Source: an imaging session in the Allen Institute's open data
# Inhibitory cells in a resting visual cortex: a 4 Hz rhythm and the cells that rise with it

This mouse was meant to be learning that a change on a screen earns water. For most of the hour it sat still and let the changes pass. That gave a long look at the inhibitory neurons of visual cortex in an awake animal at rest, interrupted every minute or two by a drop of water.

The resting network pulsed about four times a second, in short bursts. A quarter of its cells were least active when this rhythm was strong. A small group near the surface did the opposite: they rose with the rhythm, went nearly quiet after a drop of water, and took about half a minute from the start of a drink to recover. One might expect the resting pattern to deepen over an hour of growing idleness, but it faded. Throughout, the same population held an almost perfect record of which grating was on the screen.

## The circuit and the experiment

Cortical inhibitory neurons fall into a few families, known from other work. Parvalbumin cells inhibit the cell bodies of excitatory neurons, and somatostatin cells inhibit their dendrites. VIP cells mostly inhibit other inhibitory cells and become active with arousal. Layer 1, just under the surface, holds neurogliaform cells and their relatives, which spread slow inhibition over the tips of dendrites.

Here the calcium indicator jGCaMP8s was targeted to all inhibitory neurons of one adult female mouse. A two-photon microscope followed 869 cells in primary visual cortex, in eight planes from 45 to 302 µm deep, each 400 µm across, at 10.7 frames a second. The recording does not reveal a cell's family, so every such assignment below is a guess. Activity is given as ΔF/F, the percentage by which a cell's fluorescence exceeds its baseline; differences are in percentage points.

In this early stage of training, a stationary grating stays on the screen, typically for 8 s, then switches to the perpendicular orientation. A prompt lick earns water, an early lick postpones the switch, and ten misses in a row bring a free drop. The logged switch times ran one second late, as both the water deliveries and the neural responses showed, and are shifted accordingly here.

The mouse earned water on only 21 of 330 opportunities, none after the thirtieth minute. Twenty of those successes came within 15 s of earlier licking. It rocked its running wheel while drinking but had no sustained runs. "Rest" below means at least 30 s after a lick and 10 s before the next, with the gratings still switching. It covers 62% of the hour.

## The resting network pulses at 4 Hz

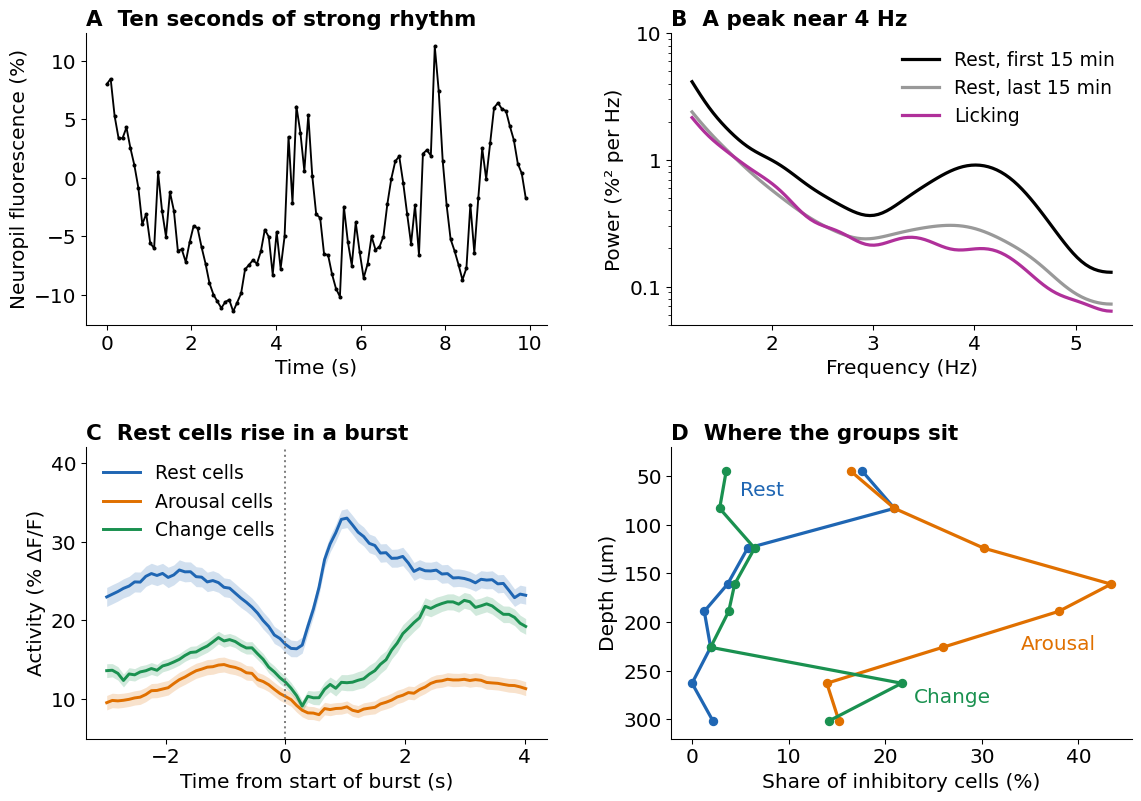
The rhythm was clearest in the neuropil, the mesh of inhibitory axons and dendrites between the cell bodies (panels A and B). Its frequency was about 3.9 Hz. At rest it came in roughly 12 bursts a minute, each lasting a little over a second and swinging the fluorescence by about 6%. All eight planes pulsed nearly in step. Cell bodies followed weakly, and some of their pulsing may be light from the surrounding mesh.

A microscope can make a fast heartbeat look like a slow rhythm. However, the planes were scanned at slightly staggered times, and the delays between them fitted a true 4 Hz signal. Movement of the brain with breathing should brighten some cells and dim others, whereas here all brightened together. Each cycle also rose faster than it fell, as calcium signals do.

Electrical recordings in awake mice have described a 3–5 Hz rhythm in visual cortex (Einstein and colleagues, 2017) and tied it to the loop between cortex and thalamus (Nestvogel and McCormick, 2022). This is probably the same rhythm, seen through the inhibitory cells that each volley of excitation recruits.

## A shallow minority rises with the rhythm

Cells differed greatly in how their activity followed the rhythm's strength over seconds. At one extreme were 55 cells (6%) with a correlation above 0.3, here called rest cells. Chance would supply fewer than one on average, and about 30 still qualify when slow trends over the hour are set aside. At the other extreme were 226 cells (26%) with a correlation below −0.3, called arousal cells because of their behaviour during drinking. A third group of 67 change cells (8%) was set apart by large responses to the grating switch. The groups are the ends of continuous distributions, and 60% of cells belong to none. Each cell's relation to the rhythm was stable, correlating at 0.86 between the earlier and later halves of the resting time.

Bursts began out of a dip shared by all three groups. Within a second the rest cells climbed from 17% to 33% ΔF/F, while the other two groups stayed low (panel C). This slow signal was their own, since the neuropil around them did not brighten with the rhythm's strength.

The groups favoured different depths (panel D). Rest cells made up 19% of cells in the top 100 µm, roughly layer 1, but only 1% of those below 200 µm. The contrast held among the cells with the cleanest signals. Arousal cells were commonest at 124–189 µm, where they made up 37%. Change cells made up 19% of the two deepest planes and 4% elsewhere.

Bugeon and colleagues (2022) identified inhibitory cells in this area by their genes. They found that one neurogliaform subtype and a probable layer 1 type of VIP cell prefer resting, oscillating states, while most VIP cells prefer running. Those two are the best candidates for the rest cells, and ordinary VIP cells for the arousal cells. The change cells may be somatostatin or parvalbumin cells. That study also found parvalbumin basket cells favouring the oscillating state, so the scarcity of deep rest cells here is a little surprising. If the rest cells are neurogliaform, they could damp input to dendrites whenever the cortex idles, though perhaps not at the very tips: rest-preferring types in that study had less of their axon in layer 1.

## A grating switch excites, then suppresses, then sets off the rhythm

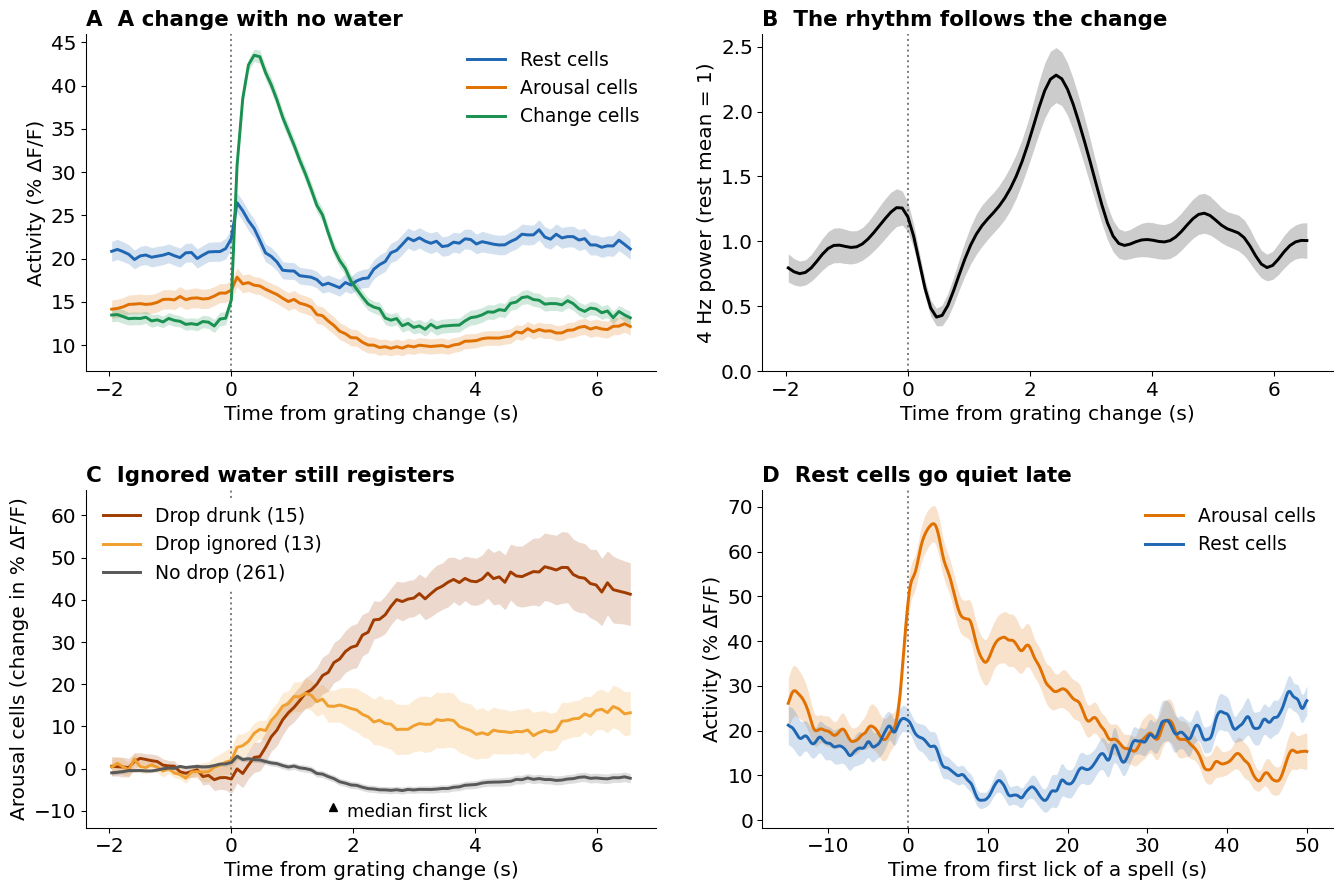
On 245 switches the mouse neither moved nor received water. Half of all cells were excited in the first 0.8 s, and 14% were suppressed. The excited share grew from 28% in the shallowest plane to 82% at 263 µm, then fell to 59% in the deepest. A bias towards depth would fit drive arriving from layer 4 below. Change cells rose by 31 points, peaked at 0.4 s and had fallen halfway back by 1.3 s (panel A).

The aftermath was about as widespread as the excitation. Between 1.5 and 3 s, 57% of cells were below their earlier level. The rhythm, briefly interrupted, then returned in force: its power peaked 2.4 s after the switch, at 2.6 times its previous level (panel B). Its individual cycles were not locked to the switch by then, so the stimulus made a burst more likely without setting its beat.

A switch that brought no water thus pushed the arousal cells down and the resting rhythm up. A plausible mechanism is that strong visual drive is followed by inhibition of thalamic neurons, which then fire in rhythmic rebounds. Against a single cause, deeper dips in the arousal cells were barely related to stronger bursts from one switch to the next.

The response to the switch did not wear out. In successive quarters of the hour, change cells rose by an average of 31, 24, 30 and 25 points, with no reliable trend. They responded slightly more when the previous grating had stood for over 11 s than for under 8 s (32 against 26 points), which suggests slow recovery from adaptation.

## Water registers even when the mouse ignores it

Twenty-eight free drops arrived when the mouse had not licked for at least 15 s. It drank 15 of them, starting a median of 1.7 s after the switch. It left the other 13, all after minute 26, untouched for at least 10 s.

At first the arousal cells treated both kinds alike (panel C). Between 0.5 and 2 s they rose by 17 points for drops that were drunk and 15 for drops that were ignored. Switches without water lowered them by 1 point. The rhythm collapsed to about a sixth of its resting power after either kind of drop. Even the six ignored drops with a motionless wheel raised the arousal cells by 12 points, although movements of the face cannot be excluded.

The two cases parted at about the time licking began. Over the next five seconds the arousal cells stood 43 points above their starting level if the mouse drank, and 11 if it did not. These cells may receive two inputs: an alert that something has happened, perhaps from the click of the water valve, and a larger drive that accompanies action. A single arousal signal that either grows or dies away would look the same. VIP cells across the cortex are known to respond to reward and punishment (Szadai and colleagues, 2022). In this session the early part of such a response needed no drinking.

There was little sign of a decision forming here. Arousal cells began to climb more than a second before the first lick, but the wheel began to move at about the same time, and usually a free drop had just arrived. When the mouse had licked recently, their level before a switch did not predict success. In the first half second, change cells responded somewhat more on successes than on comparable misses (32 against 26 points), but the difference was no longer reliable once the grating and prior activity were allowed for.

## Rest cells go quiet late and for long

The mouse began 23 spells of licking after a pause, typically lasting 11 s. In their first five seconds, 79% of all cells became more active and only 4% less so. Arousal cells went from 21% to 61% ΔF/F, rising in every spell, and the rhythm lost about 70% of its power. Twenty randomly chosen cells could tell licking from its absence with 81% accuracy, where chance is 50%. Licking, swallowing and rocking the wheel occurred together, so their contributions cannot be separated.

Rest cells followed a slower course (panel D). They rose slightly as licking began and then slid downward, from 18% ΔF/F beforehand to 6% between 8 and 20 s. The fall appeared in 52 of the 55 cells and in 21 of the 23 spells, although the cells had been picked using resting periods alone. Their raw fluorescence dropped by 5% while the surrounding neuropil changed by 0.3%, which argues against a shadow from dilating blood vessels.

They stayed near 7% ΔF/F until 10 s after the last lick, even with the wheel still. They regained their earlier level 15–20 s after that lick and overshot to 30% at 30–45 s. Licking did not always quiet them so fully: during the long opening spell of the session they averaged 22%, against 51% soon afterwards.

The slow fall did not require drinking. It also followed 12 of the 13 ignored drops, on average from 17% to 9% ΔF/F. And whenever the bursts paused during rest, these cells sank at a similar pace, from 29% just after a burst to 11% five seconds later and 7% after 8–20 s. The rhythm's recent strength, related to these cells at rest alone, predicted most of their fall and recovery around a drink.

The simplest reading is that bursts drive the rest cells, and that their activity and calcium ebb over seconds once arousal stops the bursts. Acetylcholine, which is released during arousal, might also inhibit them directly, since Bugeon and colleagues found that rest-preferring types express more of its inhibitory receptors. The timing here cannot tell the two apart.

## The resting pattern faded over the hour

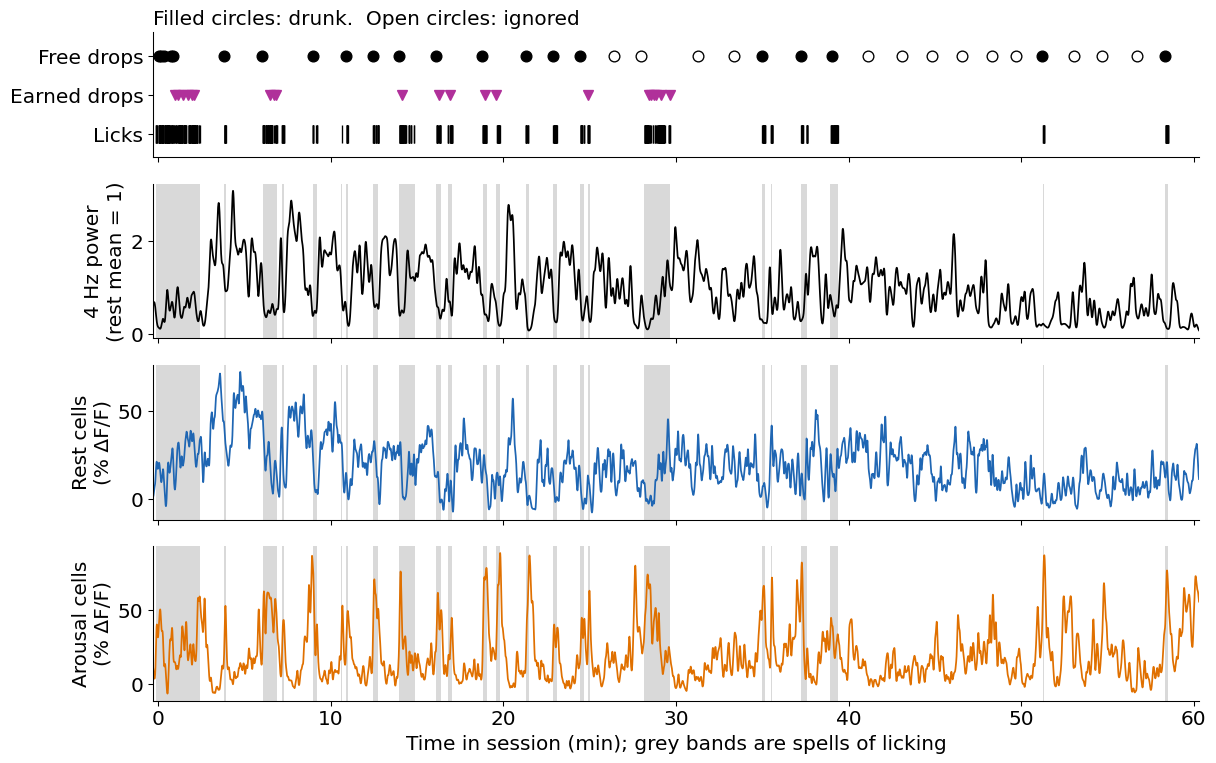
The mouse ignored 13 of its last 18 free drops. Drowsiness is the obvious explanation, and it might be expected to strengthen the resting pattern. The cells went the other way. Between the first and last quarter of the hour, counting only rest, the rhythm's power fell by 65% and its bursts from 18 to 9 a minute. Fluctuations at somewhat lower frequencies also fell, by 39%.

Rest cells dropped from 41% to 11% ΔF/F, and arousal cells rose from 10% to 19%. Part of this follows from how the groups were defined. When they were chosen without regard to slow trends, the shifts were smaller but remained: 31% to 11%, and 13% to 18%.

The decline did not simply track the mouse giving up. Rest cells were already down to 22% by minutes 20–25, when it still drank every free drop, and they fell again after minute 45. The rhythm lost most of its power after minute 25.

A deteriorating image is an unlikely cause. The neuropil's brightness changed by less than 1%, and its response to the switch was about 5% in both the first and last quarters. Average activity across all cells stayed near 15%. Nor was the decline simply due to fewer drinks, since it also appeared at matched times after licking.

Stillness at minute five and stillness at minute fifty-five were therefore different states of the inhibitory network. One guess is that the rhythm belongs to a relaxed animal and that the mouse grew tense or restless. Another is that it slid into a drowsier state which lacks this rhythm, though the busier arousal cells count against that. Pupil measurements, which were not available, would help decide.

## Inhibitory cells hold a standing picture of the bars

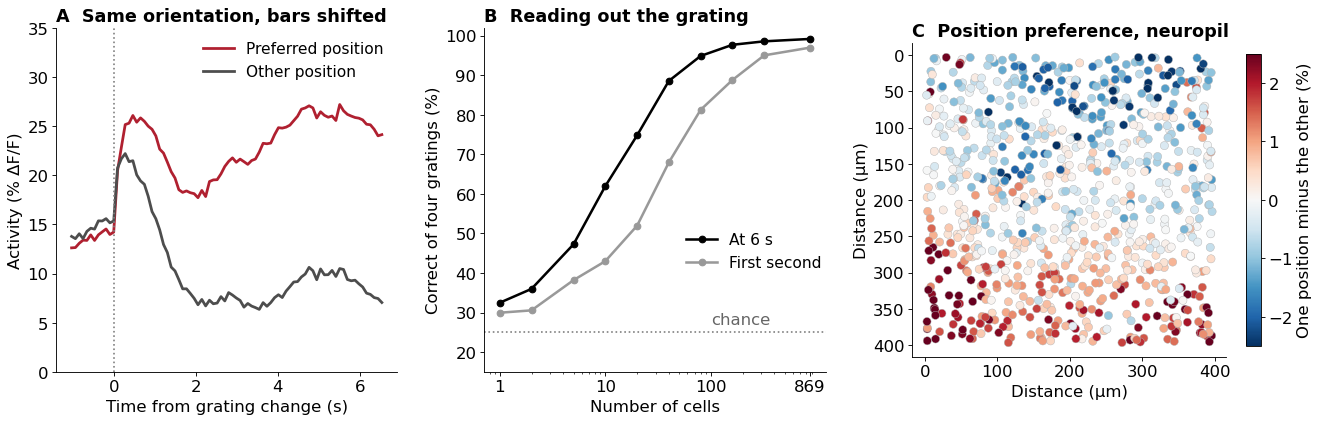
Each orientation came in two versions, turned 180° from each other. For a stationary grating, this should only move the light and dark bars to different positions. Many inhibitory cells pool input from diverse neighbours, so they might be expected to miss the difference.

Six seconds after a switch, 72% of cells distinguished the two versions of at least one orientation. Across the population, the two versions differed almost as much as perpendicular gratings did. For one orientation, 306 selective cells, tested on presentations not used to pick them, held 26% ΔF/F for their preferred version and 9% for the other (panel A). For the second orientation the gap was smaller, 22% against 12%. Even the arousal cells were partly visual, being about twice as active under one orientation as under the other.

At six seconds, 20 random cells identified which of the four gratings was showing on 75% of held-out presentations. Eighty cells reached 95% and the whole population 99% (panel B). Twenty change cells alone reached 90%. Blind guessing gives 25%, and knowing that the orientations alternate gives 50%. The population was still right on 44 of 45 gratings that had stood for 15 s. It also identified 97% of the gratings that the mouse missed, within their first second, so the failure to respond was not for lack of visual information in this cortex.

Small groups of cells did worse in the first second, when 20 cells scored 52%. The later improvement may reflect calcium building up, because estimates of firing showed a difference that persisted without growing. The firm result is that the pattern outlasts the response to the switch by many seconds.

Preference for bar position formed broad patches in the neuropil, a few hundred micrometres across (panel C shows one orientation). Cell bodies followed such patches only loosely, correlating with their neighbours at about 0.2. The source of the patches is uncertain. In the cortical map of visual space, adjacent patches look at different parts of a bar. But that should make perpendicular gratings lay down bands in different directions, and here both patterns varied along nearly the same axis. The clusters of light-preferring and dark-preferring neurons reported in mouse visual cortex (Tring and colleagues, 2022) are another candidate. Either way, a still image seems to lay down a lasting pattern of inhibitory activity, while arousal and rest shift the balance among the cells on top of it.

All of this comes from one hour in one mouse that barely performed. The most useful next test would be to identify the shallow rest cells by their genes, and to see whether they and their rhythm persist once the animal has learned the task.

